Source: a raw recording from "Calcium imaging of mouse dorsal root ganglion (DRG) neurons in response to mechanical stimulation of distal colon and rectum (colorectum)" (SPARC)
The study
Colorectum, spinal nerves and T12 to S1 DRGs were removed together and kept in 32–34 °C Krebs solution. The colorectum was distended, sheared by fluid flow along its lining, then exposed to chemicals, to characterise the sensitivity of its sensory neurons and map them across ganglia.

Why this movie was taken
It is one of many recordings in that survey, not chosen for what it shows. It is the T13 ganglion of a female mouse, 29.9 weeks, saline group. The stimulus, read from the file name, is probably graded distension (15 to 60 mmHg); onset times are not recorded. VGLUT2 sensory neurons express GCaMP6f (brighter when calcium rises); only a small share of a ganglion's neurons serve the colon. Top: widefield fluorescence, reduced in size. Bottom: same field, aligned, each spot's rise over baseline relative to its surroundings (black none, white 4%), lightly smoothed; it hides field-wide changes, and focus shifts, movement or debris can light it up. Rings or crescents there when tissue shifts are probably dust. 175 frames, one in 12 of 2100, so brief events can be missed. No time stamps (complete recordings last about 30 to 35 s); scale not recorded.

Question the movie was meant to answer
Do any neurons in this ganglion change calcium during the stimulus, and if so which and when?

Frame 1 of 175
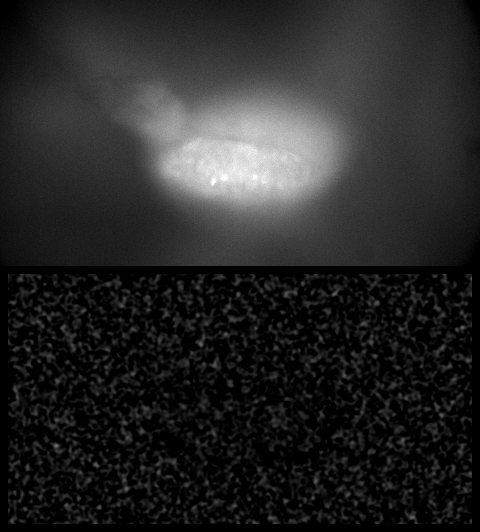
The T13 ganglion holds the cell bodies of pseudounipolar sensory neurons, each with one axon that splits into a branch to the periphery and a branch to the spinal cord. In the mouse, colonic afferents at this level generally run through the lumbar splanchnic nerves, and most neurons here serve skin, muscle or other viscera. When the colorectum is distended, stretch should open mechanically gated channels in the endings of its afferents. Spikes then travel to the ganglion, invade the soma and open voltage-gated calcium channels, and GCaMP6f reports the calcium that enters. Graded pressure, if that is the stimulus, would help separate low-threshold from high-threshold afferents.

The ganglion is the bright oval packed with small rounded somata, and the dimmer strand leaving one end is probably its nerve or root. A few somata near one edge outshine their neighbours. That may reflect more indicator, higher resting calcium, damage or better focus, so it does not by itself mean they are firing. The rise-over-baseline map shows only fine grain, no stronger over the ganglion than outside it, so no neuron is detectably responding yet. A uniform change across the ganglion would not appear in that map.

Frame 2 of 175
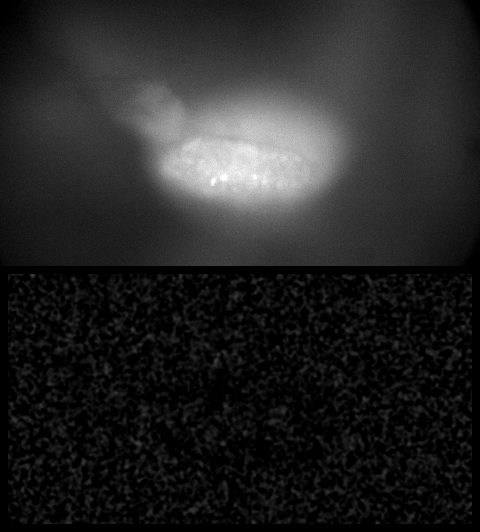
The T13 neurons stay quiet over this interval, roughly 0.2 s if the recording is of typical length. No soma rises above its surroundings: the rise-over-baseline map still shows only fine grain, a little fainter than before and no more concentrated over the ganglion than over the empty bath, so that dimming is noise and not calcium being cleared. The few bright somata near the ganglion's edge keep their brightness and add nothing to the map, which fits a steady difference in indicator, resting calcium or focus better than a burst of spikes beginning now.

GCaMP6f generally rises within tens to hundreds of milliseconds of a spike burst and takes longer to decay, so a strong burst in this window would probably have left a spot. A single spike could still be missed. The silence may simply mean distension has not started, or that few neurons in this ganglion serve the colon.

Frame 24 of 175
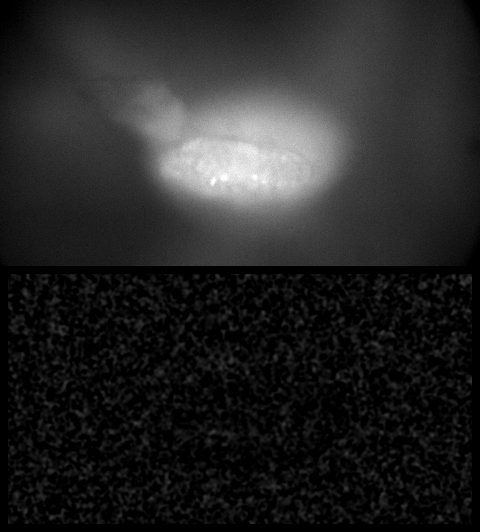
The T13 neurons remain at rest for roughly another four seconds, if the recording is of typical length. No soma shows a rise that stands clear of the noise and lasts from one sampled moment to the next. A faint streakiness crosses the packed somata at the end, but it is no brighter than the grain over the bath and is not confined to a cell, so slight tissue movement or a small focus change explains it better than calcium entry. The brightest somata near the edge stay bright without a sustained rise, which strengthens the reading that their brightness is a resting difference.

This longer silence says more than the first brief one. A neuron firing a sustained train would probably build up somatic calcium over seconds, because entry with each spike outpaces clearance, and sparse sampling should still catch that. Isolated spikes could escape. Without the pressure trace, the frames cannot separate an undistended colon from one whose afferents here are below threshold or lie in other ganglia.

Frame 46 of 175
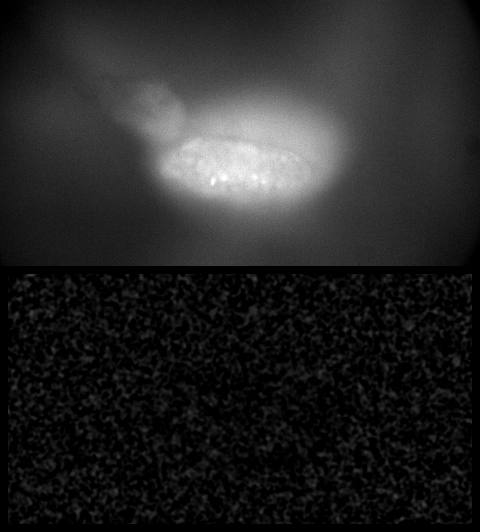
One small soma among the bright cells near the ganglion's edge may be showing weak calcium activity, while the other T13 neurons remain at rest about a quarter of the way through the recording. It brightens by about 0.8% against its immediate surroundings over frames 24 to 30, falls back by 31 to 37, and is slightly raised again from about frame 38. In the rise-over-baseline map this barely clears the grain, so a cursory look misses it, but no other resolvable soma changes as much in the first episode, and its brightest neighbours stay level. A few spikes would explain such small rises, because each adds little calcium and the light of surrounding cells dilutes it.

The second rise is closer to the scatter among other somata, so it is only a suspicion. The first episode lasts a little over a second, if the recording is of typical length, and nothing in the tissue accompanies it, so spontaneous firing is possible. If distension has begun, most afferents in view are below threshold, out of focus or not colonic.

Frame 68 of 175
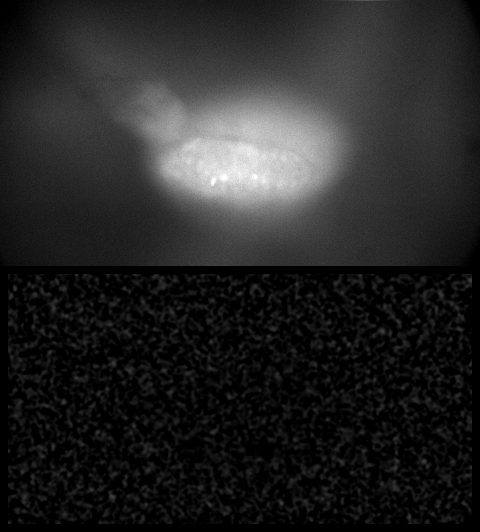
The small soma near the ganglion's edge loses its marginal elevation, and the T13 neurons are quiet by about 39% of the way into the recording. Its brightness stays slightly raised until about frame 64, then drops by about 0.6% by frames 65 to 69, more than any other resolvable soma changes at that moment. Very weak firing that stopped would explain this, with pumps and buffers removing the little calcium that had built up. The ganglion also creeps sideways by a tiny fraction of a soma's width and settles back around frame 62, just before the cell falls, so tissue movement and the signal may be linked.

A rise this small could still be chance. If pressure in the colon moved the ganglion and stretched afferent endings together, both changes would follow from the same drive, but the movement here is too slight to establish that. The rest of the resolvable neurons show no sustained local rise, so any colonic afferents among them are below threshold, firing sparsely or out of focus.

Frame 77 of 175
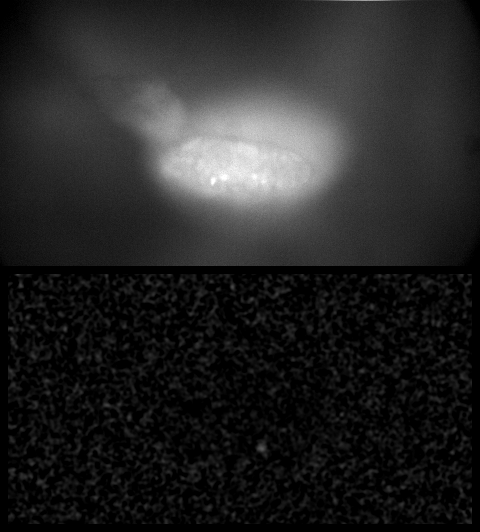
The small soma among the bright cells near the ganglion's edge begins a clear calcium rise. It starts brightening at frame 70 and is near its plateau by 73 to 74, under a second if the recording is of typical length, then holds through 77. Against its immediate surroundings it gains roughly 1.5 to 2%, several times the scatter among the other somata, while its bright neighbours stay level. Spikes invading the soma and opening voltage-gated channels would load calcium at this speed, and continued firing would hold it.

The whole ganglion shifts at the same time, starting at frame 70, by a few hundredths of a soma's width. That shift is too small to produce the rise by moving the cell sideways, and the neighbours do not brighten or dim as a focus change would require. A depth change specific to this cell remains possible. The coincidence is biologically suggestive: distension could tug the attached nerves, moving the ganglion, while it stretches afferent endings and makes this neuron fire. No pressure trace confirms that, so chance or spontaneous firing with movement is not excluded.

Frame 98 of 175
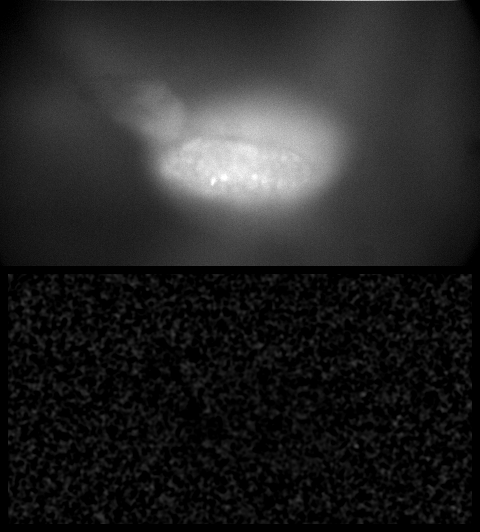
The edge neuron keeps its calcium raised through frame 93, then returns to baseline within about half a second, so this was a sustained response of four to five seconds, if the recording is of typical length, and not a brief burst. Its signal falls to roughly two thirds after frame 83, stays there for ten sampled moments, then disappears between 93 and 95. An afferent that fires fast at first and adapts to a slower rate would give this shape, with calcium cleared once firing stopped. Nearby bright somata stay level.

The ganglion moves back toward its earlier position at frame 94, just as the calcium falls. Rise and fall have now both coincided with tissue movement, which fits a stimulus that began at about frame 70 and ended at about 93, such as a held distension. Movement alone explains the signal poorly, because the displacement is tiny and other cells do not follow.

A second spot, at the border of the packed somata beside the nerve-like strand, flickers at frames 79 to 81. It is too brief, and too close to a sharp edge, to call a response.

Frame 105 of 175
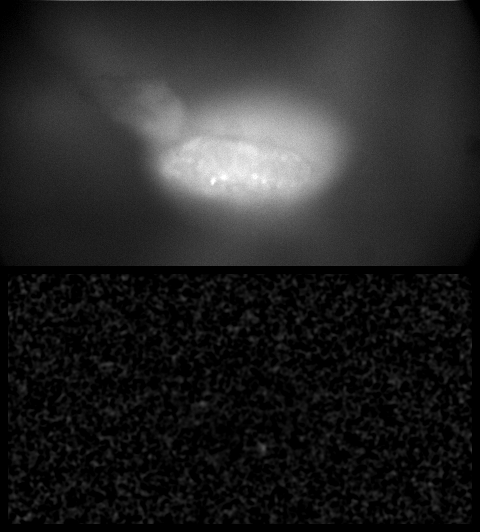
The edge neuron starts a second clear calcium rise, and the ganglion's movement precedes it slightly. The tissue shifts abruptly between frames 101 and 102; the neuron is still at baseline at 102, begins to brighten at 103, and reaches most of its new level by 104 to 106. A lag of a few tenths of a second, if the recording is of typical length, is longer than a pure movement artefact should show but fits spikes loading the soma with calcium. The signal sits on the same soma as the earlier response, so this is almost certainly the same neuron firing again.

It began its earlier rise 32 sampled moments before, and the ganglion moved then too. Renewed stretch of the colon would account for both.

A second patch appears at the border beside the nerve-like strand from frame 102, in step with the movement. It lies along a sharp margin where displacement can mimic brightening, so it is less convincing, although a neuron there may be responding as well.

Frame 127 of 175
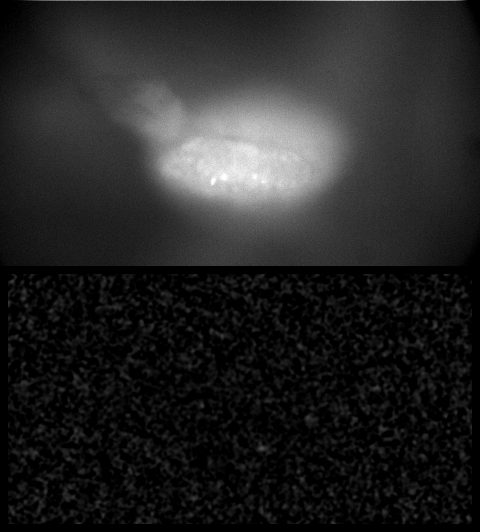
The edge neuron holds its calcium raised throughout this interval, about four seconds if the recording is of typical length, while the ganglion stays displaced. The plateau is nearly level, a little weaker by the end, so the cell was probably still firing with entry nearly balancing clearance. A single brief burst would have decayed long before. The neighbouring somata do not share the change, which makes a field-wide focus shift a poor explanation.

The patch beside the nerve-like strand is strongest at about frames 108 to 117, then drops to about 60% and stays faintly visible to 127. A second neuron's firing could do this, but the patch lies along the sharp border, so the sustained displacement may contribute.

A third weak patch appears at the end of the packed somata farthest from the strand at about frame 122 and stays cell-sized in one place through 127. It lies where small sideways movement has little effect, so a faint response from a slightly out-of-focus neuron is plausible. It begins roughly four seconds after the edge neuron, so a shared drive would have to recruit it late; independent firing is equally possible.

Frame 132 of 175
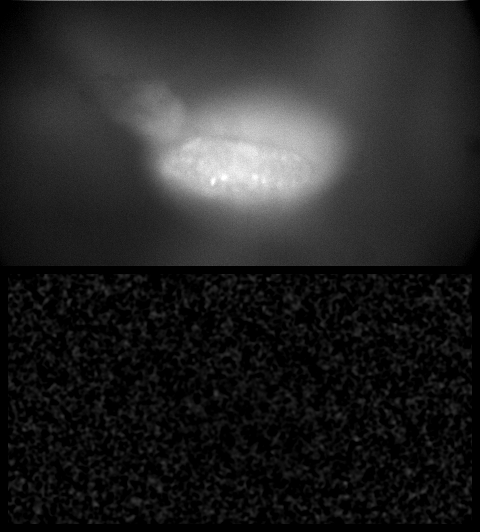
The edge neuron falls back to baseline as the ganglion returns toward its resting position, ending the second clear response. The tissue starts to move back at frame 127 and settles by about 130; the neuron's signal weakens at 128 to 129 and is gone by 131. Firing probably stopped, and pumps and buffers then cleared the calcium within about half a second to a second, if the recording is of typical length. The bright somata beside it stay level.

Rise and fall have now matched the ganglion's displacement in two successive episodes of similar length, which favours a repeated external drive such as distension held and released over spontaneous bursting. A cell-specific shift in depth could still add to the signal.

The other two weak signals end at nearly the same time: the patch beside the nerve-like strand is lost by about 129 to 130, and the one at the far end of the packed somata holds through about 129 and fades by 131. A falling shared drive would explain all three, as would the movement itself for the patch on the sharp border.

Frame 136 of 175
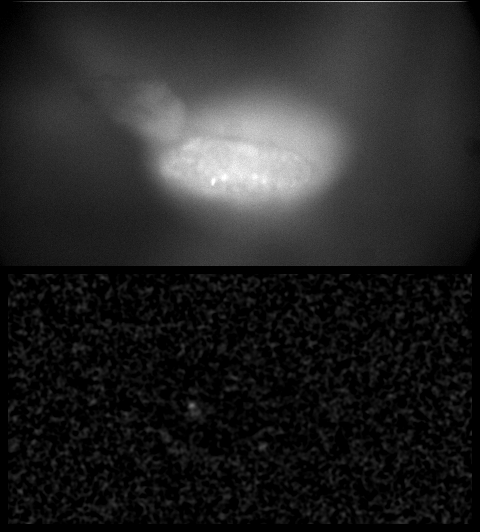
The edge neuron begins its third clear calcium rise just after the ganglion is displaced again. The tissue jumps at frame 134; the neuron is still at baseline then, starts to brighten at 135 and is clearly raised by 136. This repeats the earlier lag of a few tenths of a second, if the recording is of typical length, and comes 32 sampled moments after the previous onset. Such regularity fits a repeated stimulus that both tugs the ganglion and recruits this afferent.

A second site, at the border of the packed somata nearest the nerve-like strand, creeps up from about frame 131, peaks at 135 and remains bright at 136. It lies about one soma's width from the patch seen there in the previous episode, so it may be a neighbouring neuron. Its compact core would suit one cell, and it begins before the main jump, but small displacement of this sharp border can produce a sizeable part of the change, and faint streaks along the nearby margin show that movement is contributing. It is a weaker candidate than the edge neuron.

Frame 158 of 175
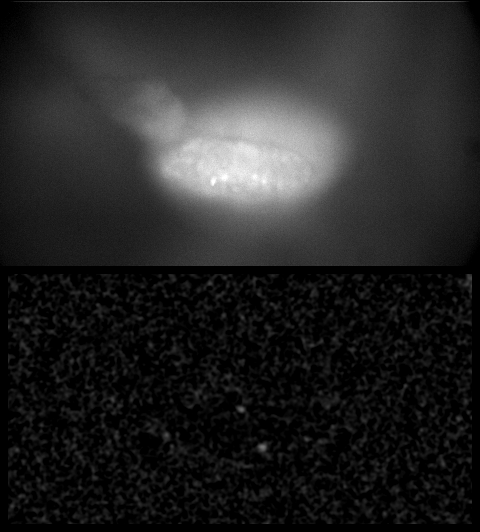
The edge neuron holds its largest calcium rise so far through frame 158, about four seconds if the recording is of typical length, while the ganglion is displaced farther than in the previous two episodes. The signal sits on the same soma each time. A larger plateau with a larger displacement would suit an afferent firing more strongly as colonic stretch increases, though the gain in brightness is modest and the extra movement could contribute.

The site nearest the nerve-like strand settles to a little over half its peak, stays there until about frame 153, then disappears within about half a second, before the displacement ends. The streak along the nearby ganglion margin follows the tissue edge and strengthens to about frame 154, so it is probably movement.

A compact spot on the upper border of the packed somata emerges at about frame 155 and has grown at every sampled moment to 158. It may be another neuron, but this border is also sensitive to displacement. A faint spot at the end farthest from the strand appears over the same moments and is still close to the grain.

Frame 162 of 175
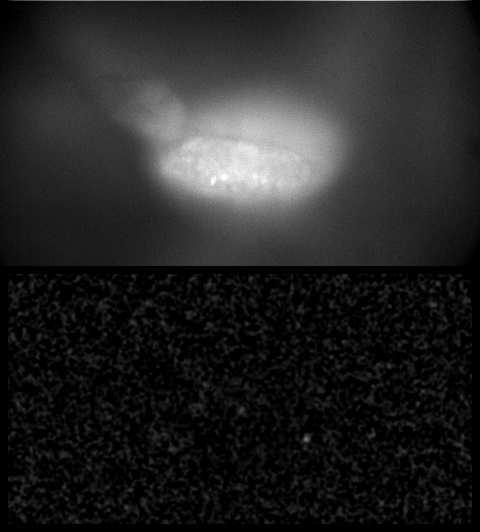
The edge neuron's third response ends as the ganglion starts back toward its resting position, while a neuron at the end of the packed somata farthest from the nerve-like strand begins a calcium rise. The tissue moves back from frame 159; the edge signal is clear at 159, weaker at 160 and nearly lost by 162. Its two earlier responses also ended within about a second, if the recording is of typical length, so this is the cell's usual fall when its drive is removed: firing stops and calcium is cleared.

The far-end soma was faintly raised beforehand, dips to 160, then brightens sharply by 162. Small sideways movement changes this soma very little, and other cells do not brighten with it, so a spike burst is the better explanation. It fires as the edge neuron falls silent, so if pressure is being released, this cell may respond to the change in stretch. One such event cannot separate that from spontaneous firing.

The spot on the upper border of the packed somata persists, somewhat weaker, and shows no sudden loss as the tissue moves.

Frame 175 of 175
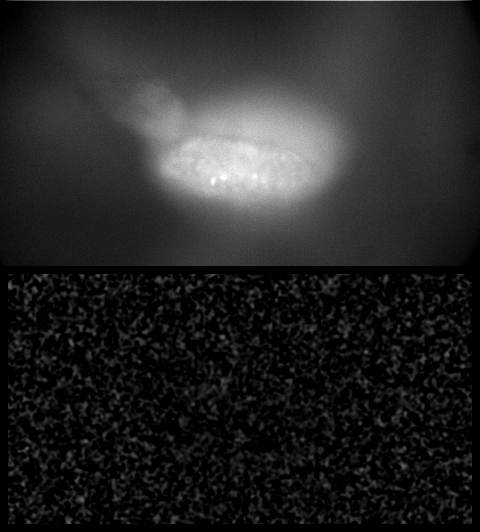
A neuron at the end of the packed somata farthest from the nerve-like strand completes a calcium transient, and no other neuron starts one. Its compact spot peaks at frame 164, falls by about half over the next four sampled moments, a little under a second if the recording is of typical length, and leaves a weak remainder to about 173 to 174. A spike burst with slowing or residual firing would explain that shape. The patch on the upper somata border lasts nearly as long, fading only from about 170. The final increase in grain spans the bath too, so it is noise.

The edge neuron is back at baseline while the ganglion drifts slowly toward its resting position. Over the whole recording this neuron rose clearly three times, at 32-moment intervals, each time just after the ganglion was displaced and falling again when it returned. Repeated distension driving a colonic afferent is therefore the best explanation, though no pressure trace proves it. The far-end neuron fired just after the last displacement ended, so it may respond to release or may have fired spontaneously.

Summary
T13 neurons carry signals from skin, muscle and viscera, and only a few should serve the colorectum. Stretch should open mechanically gated channels in colonic endings. Spikes then reach the ganglion, and calcium entering the soma brightens GCaMP6f.

The times below assume a recording of 30 to 35 s. One small soma, beside steadily bright neighbours at the ganglion's edge, rose clearly three times: frames 70 to 94, 103 to 130 and 135 to 161. Each rise was about 1.4 to 1.9% above the level before it and lasted four to five seconds. The ganglion itself was displaced over nearly the same intervals, beginning at frames 70, 102 and 134 and ending at about 94, 127 and 159. In the two later, abrupt steps the neuron's rise lagged the movement by a few tenths of a second. Before that, the cell was only marginally raised, at frames 24 to 30 and about 38 to 64. Two neighbouring sites on the border beside the nerve-like strand rose at 102 to 129 and about 131 to 154. At the end farthest from the strand, one site was faintly raised at 122 to 130 and another soma fired at 161 to 173, peaking at 164. A spot on the upper border lasted from 155 to about 172. By frame 175 the ganglion was quiet.

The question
Probably yes. The small edge soma is a strong candidate for a stimulus-driven neuron, because it rose with each of three evenly spaced displacements and returned to baseline between them. No other resolvable soma followed that rhythm as well. Sideways movement or a shared focus change would not explain it: the shifts are a few hundredths of a soma's width and neighbouring bright cells did not follow. A change in depth specific to that cell is not excluded. The far-end soma (161 to 173) is the next best candidate for a calcium rise, but came after the last displacement began to reverse, so it is not a response to held stretch. The faint far-end site (122 to 130) is weak. The strand and upper-border sites are least certain, because movement of a sharp border can mimic a rise. The movie has no pressure trace, so the link to distension is inferred from the timing, and thresholds cannot be read. Brief, deep or ganglion-wide responses could be missed.

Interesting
1. The displacements last about 24 sampled moments and recur every 32, roughly four to five seconds in every five to six. Two other recordings of this ganglion from the same day show displacement with the same spacing at different start times, which suggests a programmed stimulus more than colonic contraction or intrinsic bursting. Earlier work with a similar preparation used computer-controlled steps of 15, 30, 45 and 60 mmHg, 5 s each (PMC6513768). If that protocol applies, the three clear responses would be the upper steps, and a barely detectable rise from about frame 38 would be the first. Confidence is good for the rhythm and moderate for its being distension. A synchronised pressure record and a no-distension control would settle it.

2. The edge neuron stayed raised during each hold and fell within about a second of its end, and its third plateau was the largest. That would suit an afferent that adapts slowly and encodes stretch. A small early rise at frames 24 to 30, outside the rhythm, suggests some spontaneous firing too. Confidence is moderate, because rises near 2% are small and the displacement also grew. Full-rate traces, a calcium-insensitive reference fluorophore and cutting the peripheral nerve would test it.

3. The far-end soma brightened as the edge neuron fell. It could be an afferent sensitive to release of stretch, or a spontaneously active cell. With one event, confidence in the cause is low. Repeated steps with varied release times would distinguish these.

